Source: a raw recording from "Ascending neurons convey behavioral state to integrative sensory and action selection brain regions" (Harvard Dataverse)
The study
A screen of Drosophila ascending neurons, which project from the ventral nerve cord to the brain. Their axons are imaged in the neck connective by two-photon microscopy while a tethered adult female fly behaves on a spherical treadmill.

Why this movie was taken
The collection has one video for each of 50 driver lines; different lines label different neurons and are not controls for each other. SS51017 split-Gal4 drives OpGCaMP6f (cyan, calcium indicator) and tdTomato (red, activity-independent); overlap looks whitish. Top: side camera, fly facing right, scale unknown. Bottom: simultaneous cross-section of the connective, about 0.16 µm/pixel horizontally, vertical scale unknown. White outlines and magenta numbers are the authors' ROI marks and can hide parts of axons. The excerpt is 300 frames at 30 frames/s (0-9.97 s; seconds 109-119 of a 175 s composite), chosen automatically from fluorescence traces. The two-photon image updates only about 4.3 times/s. No CO2 puff is recorded. The panels are compressed, shrunk and noisy, and are not dF/F, so small calcium changes may be invisible; black or warped margins are probably padding or motion correction.

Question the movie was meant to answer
What does the fly do, and does fluorescence in the marked axons change in relation to its behaviour?

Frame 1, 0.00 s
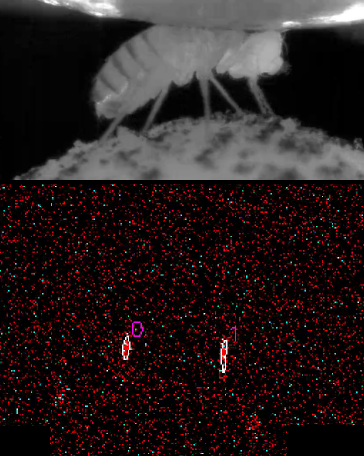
Ascending neurons have their cell bodies and dendrites in the ventral nerve cord, the fly's counterpart of a spinal cord, where leg motor circuits and leg proprioceptive input meet. Their axons climb through the neck connective to the brain and can tell it what the body is doing. In this tethered female, the connective is cut optically in cross-section, so each marked spot is an axon seen end-on. The two ROIs lie on either side of the connective, probably as the left and right members of one bilateral pair. When such a neuron fires, calcium enters through voltage-gated channels and OpGCaMP6f brightens, lagging spikes and decaying over hundreds of milliseconds or more. tdTomato is indifferent to calcium, so it locates the axon and exposes shifts caused by movement. The experiment asks whether OpGCaMP6f rises when the fly changes its behaviour.

At this moment the fly has its visible legs extended down to the ball, with no foreleg raised to the head and no hindleg on the abdomen. That fits quiet standing, though one frame cannot exclude a step in progress. Both axons show tdTomato with little visible OpGCaMP6f, consistent with low calcium and little recent firing, although small signals could be lost in the noise.

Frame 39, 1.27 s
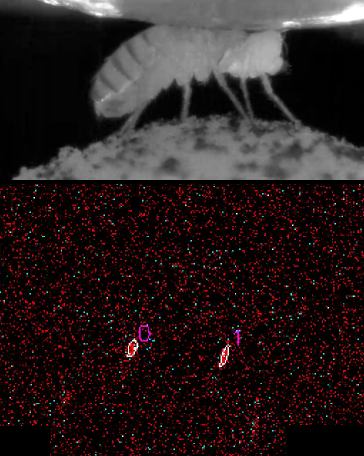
The fly makes a small turn on the spot and then launches into walking with a sharper turn. A foreleg first lifts and reaches ahead of the head, then returns to the ball by 0.43 s. Meanwhile the near face of the ball slides toward the head but its upper rim stays still, so the legs are rotating the body by roughly 15 degrees toward the near side, not backing up. Most of this is undone by 1.0 s. The earlier quiet-standing reading therefore holds only loosely. A foreleg swings forward again around 1.07 s. The near face of the ball jumps headward once more until about 1.2 s, at a little over 100 degrees per second, while the rim starts to roll rearward. By 1.27 s the ball rolls mainly rearward and the legs have new positions. Leg motor circuits in the nerve cord are probably starting alternating swing and stance, with left and right legs pushing unequally at first.

Neither axon shows a clear OpGCaMP6f rise; both remain dominated by tdTomato. Either these neurons are little recruited by this first step, or their calcium rise is too small or too recent to see. The axon profiles shift and tilt in tdTomato, so that change reflects tissue movement or its correction, not activity.

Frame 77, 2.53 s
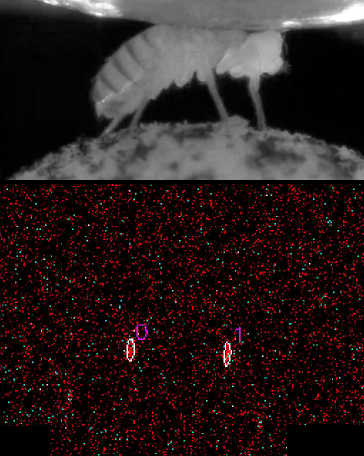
The fly completes a short bout of forward walking and then halts. The ball rolls rearward fastest until about 1.5 s, at roughly 70 degrees per second, confirming forward walking. It then slows and also rotates the other way from the first step, so the end of the bout is largely a turn toward the far side, which stops at about 1.9 s. One foreleg is off the ball and reaching ahead at 1.70 and 1.90 s, while the other stays planted, as expected when left and right legs alternate between swing and stance. The raised foreleg is down by 2.10 s. The legs ease the ball back a few degrees until about 2.2 s, then hold a steady stance to 2.53 s. The leg circuits have probably switched from rhythmic stepping to sustained postural support.

OpGCaMP6f is higher in ROI 0 for a single refresh at 1.40 s and back at its standing level by the next; ROI 1 does not change. More than a second has passed since the walk began, so indicator lag is now a weaker explanation. These neurons were probably little engaged by this bout, although a small response could still be hidden in the noise.

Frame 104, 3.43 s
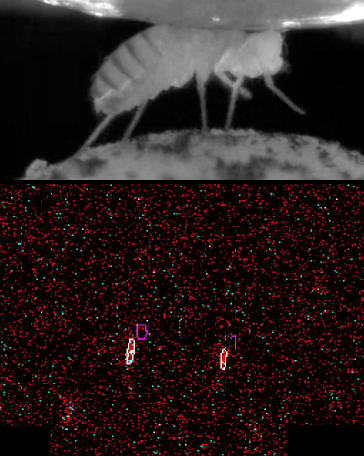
The fly leaves its stance and starts a second, more vigorous bout, turning as it walks forward. A foreleg reaches ahead by 2.83 s, when the ball has barely begun to move. By 3.00 s a middle leg is also swinging and the ball is rolling rearward. The roll carries a bump on the ball's upper rim from beneath a middle leg at 3.13 s to behind the hindlegs at 3.43 s. Over the same steps, markings on the near face of the ball hold their place or slip headward, so the body is also rotating toward its near side, at about 150 degrees per second around 3.2-3.4 s. Legs on the two sides are therefore probably pushing unequally. A foreleg and a middle leg are airborne together at 3.27 s, with more legs planted in the frames around it. This suggests rhythmic, coordinated stepping, though the far legs are too hidden to prove a tripod gait.

Both axons remain dominated by tdTomato. ROI 0 is only slightly above its standing OpGCaMP6f level at 3.26 s. The ball has moved for only about half a second, so a slow or building calcium response could still follow.

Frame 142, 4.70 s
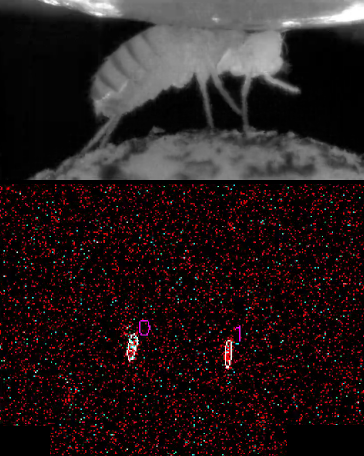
The fly keeps walking, and its leg circuits do not hold an even rhythm. Strong stepping is visible at 3.63 s, when a foreleg still reaches far ahead of its planted partner. The ball then slows to roughly 20-30 degrees per second and almost pauses near 3.8-3.9 s. From about 3.95 s it is driven rearward quickly again, at about 60-75 degrees per second through 4.1-4.5 s, so the legs keep delivering thrust even as both forelegs touch down at 4.27 s. Forward roll eases once more by 4.6-4.7 s as the fly veers toward its far side, with a foreleg and a middle leg raised together at 4.70 s.

The ROI 0 axon now shows more OpGCaMP6f than in stance in most refreshes (3.72, 3.95, 4.42 and 4.65 s). Over this interval its ratio to tdTomato averages about a fifth above the standing level, and tdTomato itself does not rise, so a small calcium increase fits better than the axon moving into focus. Single refreshes are noisy, and the ROI outline hides part of the axon. ROI 1 stays at its standing level. Seconds into the bout, one axon of this probable pair may be weakly recruited while the other shows nothing visible.

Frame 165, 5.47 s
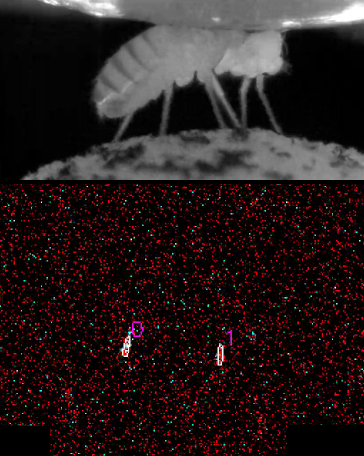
The fly walks forward fast and then turns toward its near side before almost stopping. The ball is carried quickly rearward until about 5.17 s, with surface landmarks passing from beneath the middle legs toward the hindlegs. A foreleg is off the ball at 4.97 and 5.07 s and reaches far ahead at 5.20 s while its partner stays planted. From 5.2 to 5.4 s the near face of the ball stands still or creeps headward while its rim still rolls rearward: forward thrust has halved and the body is rotating at about 100 degrees per second. A middle leg swings forward at 5.34 s and lands beside a foreleg by 5.47 s, when all visible feet are down and the ball is nearly still.

OpGCaMP6f in ROI 0 drops to its standing level at 4.88 s but is raised again at 5.12 and 5.35 s, while tdTomato does not rise with it. ROI 1 is unchanged. This supports a weak, fluctuating calcium increase in one axon during the bout. An unmarked patch on ROI 0's side shows some OpGCaMP6f from 4.97 to 5.34 s, then fades; it may be another labelled process, but tissue movement could also bring it into focus.

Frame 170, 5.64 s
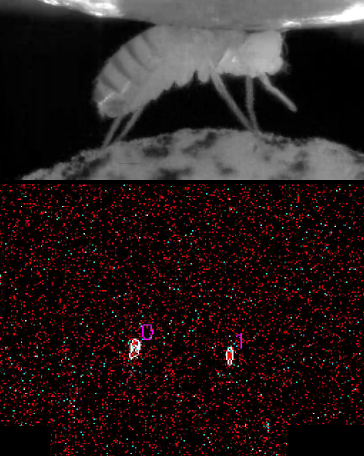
The fly ends its brief hesitation with a sharp turn toward its far side. The ball hardly moves until 5.54 s while one foreleg reaches ahead, and a middle leg also appears to lift at 5.50 s and come down again by 5.54 s. Once that foreleg plants, at 5.57 s, the near face of the ball is swept rearward faster with each frame, but its upper rim moves much less. The motion is therefore mostly rotation of the body, reaching well over 200 degrees per second, with only modest forward thrust. The partner foreleg lifts at the same time and is reaching ahead by 5.64 s. This handover fits the planted near-side legs pushing harder than the far ones, reversing the direction of the turn just before. Descending commands or leg feedback could bias the two sides in this way, though these frames cannot tell which.

The connective image refreshes only once here, at 5.60 s. ROI 0 stays slightly above its standing OpGCaMP6f level. ROI 1 also shows more at its edge than in any earlier refresh, but one refresh cannot separate activity from noise. Their shorter profiles reflect tissue movement.

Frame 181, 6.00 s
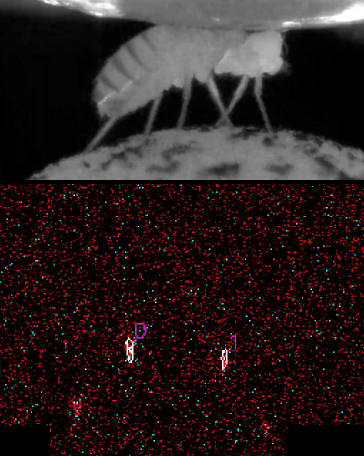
The fly comes out of its sharp turn into forward walking, and its legs drive the ball in pulses. The rotation toward the far side fades from over 200 to about 40 degrees per second by 5.8 s, while forward roll grows. The foreleg raised at the restart is down by 5.77 s, and its partner lifts by about 5.80 s, which fits left-right alternation. The ball rolls slowly as a foreleg starts another reach, between 5.87 and 5.94 s, then surges as that reach ends by 6.00 s. Propulsion is probably greatest as stance passes between legs, although quick lifts could be missed. A middle leg also swings at 5.87 s and is down by 5.94 s.

The connective image refreshes once, by 5.87 s. Both axons lengthen and shift in tdTomato, again reflecting tissue movement. ROI 0 holds its raised OpGCaMP6f while its tdTomato is no stronger than in stance, so the ratio remains well above the standing level; ROI 1 is back near its own. The weak one-sided signal therefore outlasts both the hesitation and the turn.

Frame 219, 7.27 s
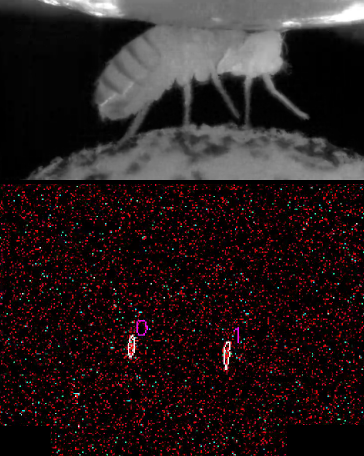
The fly sustains forward walking, and its leg circuits let speed dip and add a turn without ending the bout. A foreleg reaches ahead at 6.20 s while the ball rolls rearward, with a burst near 6.35 s. Both forelegs are down close together by 6.44 s, and forward roll nearly lapses until about 6.6 s. As it recovers, the near face of the ball drifts headward while the rim rolls rearward, so the fly rotates toward its near side at up to about 100 degrees per second until about 6.8 s. A foreleg is reaching again at 6.64 s. Rearward rolling then continues in pulses to 7.27 s, when a foreleg and a middle leg are raised together. These legs probably return while the planted ones supply propulsion.

In ROI 0, OpGCaMP6f is still raised at 6.05 s but then falls back toward its standing level by 6.7-7.2 s, although stepping goes on. The signal therefore does not simply mirror walking. It may adapt, or follow some feature of the steps that this view misses. ROI 1 stays flat.

The unmarked patches on the two sides of the connective, faintly visible since the start, still vary in both markers, so tissue movement could explain their flicker.

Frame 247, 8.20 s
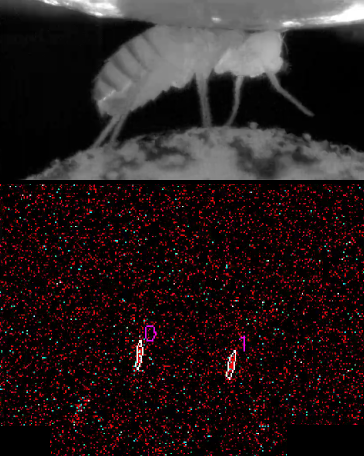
The fly swings through two large turns in opposite directions and then walks forward. From about 7.42 to 7.67 s the near face of the ball is swept rearward while its rim hardly moves, so the body rotates toward its far side by roughly 40 degrees, peaking near 210 degrees per second. Both forelegs and both middle legs are down at 7.57 s, in the middle of this turn. The ball then reverses. By 7.74 s its near-face markings run headward, and the fly rotates back toward its near side by more than 50 degrees by about 8.05 s, at up to 220 degrees per second. From about 7.8 s the rim also rolls rearward, so this second turn is made while walking forward. One middle leg trails toward the hindlegs at 7.90 s and is probably the one swinging forward at 8.04 s. Forward roll then dominates to 8.20 s as a foreleg reaches again. Left and right leg circuits are probably trading the larger push.

Both axons look much as they did in stance through both turns, so fast rotation alone does not visibly recruit them. ROI 0 shows more OpGCaMP6f at 8.14 s only. The unmarked patch on ROI 0's side also brightens in OpGCaMP6f then, but the opposite patch does not, which gives no sign of shared activity.

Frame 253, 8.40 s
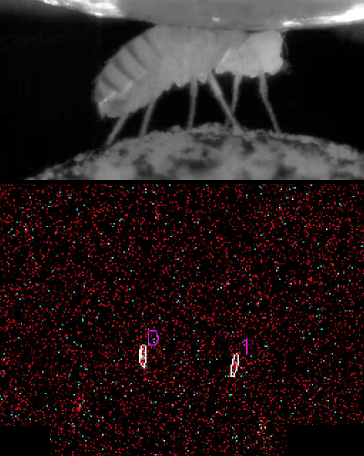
The fly walks forward while veering toward its far side. Ball markings travel rearward in every frame, from beneath the forelegs toward the hindlegs, but the near face moves more than forward roll alone would give. The fit is moderate forward roll, about 35-65 degrees per second, with a similar or larger rate of turning. The foreleg reaching at 8.20 s appears planted by 8.24 s, while its partner reaches ahead and comes down by 8.30 s. A hindleg has also stepped forward by then. At 8.37 s a foreleg and a middle leg swing together, and both land by 8.40 s. If the forelegs alternate, the first returns to its reach after about 0.17 s, roughly six cycles per second. Premotor circuits are therefore probably running a regular swing-stance rhythm, with the near-side legs pushing somewhat harder.

The connective image refreshes once, at 8.40 s. Both marked axons look shorter as tissue moves, and their outlines cover much of them, but no OpGCaMP6f rise is clear. The unmarked patch on ROI 0's side has lost most of its OpGCaMP6f, and the opposite one is unchanged.

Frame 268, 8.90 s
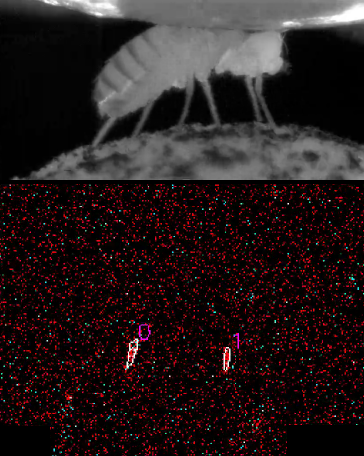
The fly's leg circuits let forward propulsion lapse, then recover fast walking. Forward roll is slight from about 8.42 to 8.6 s, although a foreleg is already swinging ahead by 8.47 s. The near face of the ball still slides rearward, so the fly continues to veer toward its far side, at about 65-100 degrees per second. Forward roll then builds to about 70 degrees per second by 8.7-8.8 s, while a foreleg reaches far forward and a middle leg swings off the ball at 8.67 s. The supporting foreleg's foot stays well forward even as the ball turns back, so the two forelegs probably exchange stance more often than these frames resolve. By 8.90 s all six feet appear down and the ball is still rolling fast.

ROI 0 shows more OpGCaMP6f at 8.60 s, falling toward its standing level by the next refresh; ROI 1 does not change. The signal recurs in one axon but is not sustained. The unmarked patch on ROI 0's side strengthens in both markers at 8.67 s and weakens in both by 8.90 s, so movement through focus changes its brightness.

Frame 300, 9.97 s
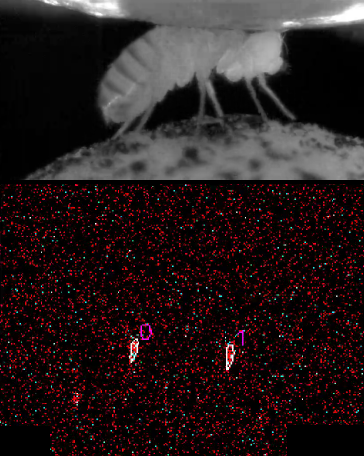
The fly keeps walking forward, but its leg circuits deliver thrust in pulses separated by pauses, so the recovery of fast walking at 8.90 s was short-lived. The ball rolls quickly rearward until about 9.0 s, then stops abruptly and only drifts through 9.44 s, with a slight rock toward the head near 9.35 s. A foreleg nevertheless reaches ahead at 9.27 and 9.44 s, and a middle leg has lifted by 9.44 s. Both are down by 9.60 s as the ball rolls rearward again, and this thrust continues until about 9.80 s. By 9.97 s a foreleg is reaching again while the ball has stopped or shifted slightly toward the head. Return strokes can evidently proceed while the stance legs hold the body rather than push it, probably because premotor circuits vary stance force partly independently of swing.

Both marked axons remain dominated by tdTomato. ROI 0 is at most slightly above its standing OpGCaMP6f level in these last refreshes, and ROI 1 is not clearly different from its own. Over the ten seconds, walking is accompanied by a weak, fluctuating rise in one axon, strongest between about 3.7 and 6.1 s, while the other shows no visible response.

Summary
SS51017 neurons carry nerve-cord information to the brain through axons in the neck connective. The two marked axons are probably a bilateral pair. Spiking should admit calcium and brighten OpGCaMP6f, while tdTomato shows where the axons lie.

The fly makes a small turn on the spot with a foreleg reach (0.1-0.5 s), walks briefly (about 1.07-1.9 s), and stands until about 2.8 s. It then walks for most of the remaining movie. Forelegs and middle legs swing ahead while planted legs push the ball rearward, in pulses that dip near 3.85, 5.5, 6.5, 8.5 and 9.0-9.4 s. Turning is as prominent as forward thrust. The body rotates toward its near side at about 1.1, 3.2-3.4, 5.2-5.4, 6.5-6.8 and 7.7-8.0 s, and sharply toward its far side at about 5.6-5.7 and 7.5-7.6 s, faster than 200 degrees per second at the peaks.

tdTomato dominates both axons, whose profiles shift with tissue movement. OpGCaMP6f in ROI 0 rises weakly during the long bout, mainly from 3.7 to 6.1 s; ROI 1 does not visibly change.

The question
The movie answers this partly. The behaviour is clear: brief standing, turning, and pulsed forward walking, with no grooming seen.

Calcium gives a weak answer that single frames hide. When refreshes are pooled, ROI 0's OpGCaMP6f-to-tdTomato ratio is about a fifth higher at 3.7-6.1 s than in stance. Its OpGCaMP6f tracks recent forward rolling of the ball (rank correlation about 0.5), while its tdTomato does not, so tissue movement is an unlikely cause. The link is loose: the first short bout gives only one raised refresh, the signal falls by 6.7-7.7 s although the fly keeps moving, and it returns only briefly at 8.14 and 8.60 s. ROI 1 shows no such relation.

So weak walking-associated recruitment of one axon is supported, and strong recruitment of either is unlikely here. The compressed display, the outlines over the axons and the single long bout limit this. Other behaviours, including responses to a puff, remain untested.

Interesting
1. The calcium change is one-sided. Left and right axons of another ascending class, the dorsal moonwalker neurons, are strongly correlated (PMC6197219), so a pair that differs would be notable. ROI 1 is narrower and more hidden by its outline, so a missed response is possible. Confidence is low to moderate. Raw dF/F from both axons over many bouts, split by left and right turns, would test it.

2. Leg swing and thrust sometimes separate. At 9.27-9.44 s a foreleg reaches while the ball barely turns. Premotor circuits may set stance force partly independently of swing. I am fairly sure of the observation, not the cause. High-speed tracking of all six legs with ball rotation, then silencing leg load sensors, would test it.

3. The abdomen rides higher when the ball rolls forward faster (rank correlation about 0.5), as at 3.2-4.2 and 7.8 s, but it sinks near 5.0-5.6 and 7.0-7.2 s despite stepping. Posture may change with walking drive, or the hindlegs may alter body pitch. Confidence is low. Abdomen angle could be tracked against ball speed over the full recording.

4. Faint unmarked patches lie on both sides of the connective throughout. The one on ROI 0's side brightens in OpGCaMP6f near 4.9-5.1 s, but its two markers partly vary together, so movement through focus remains a good explanation. Volumetric imaging and single-cell labelling would separate these.

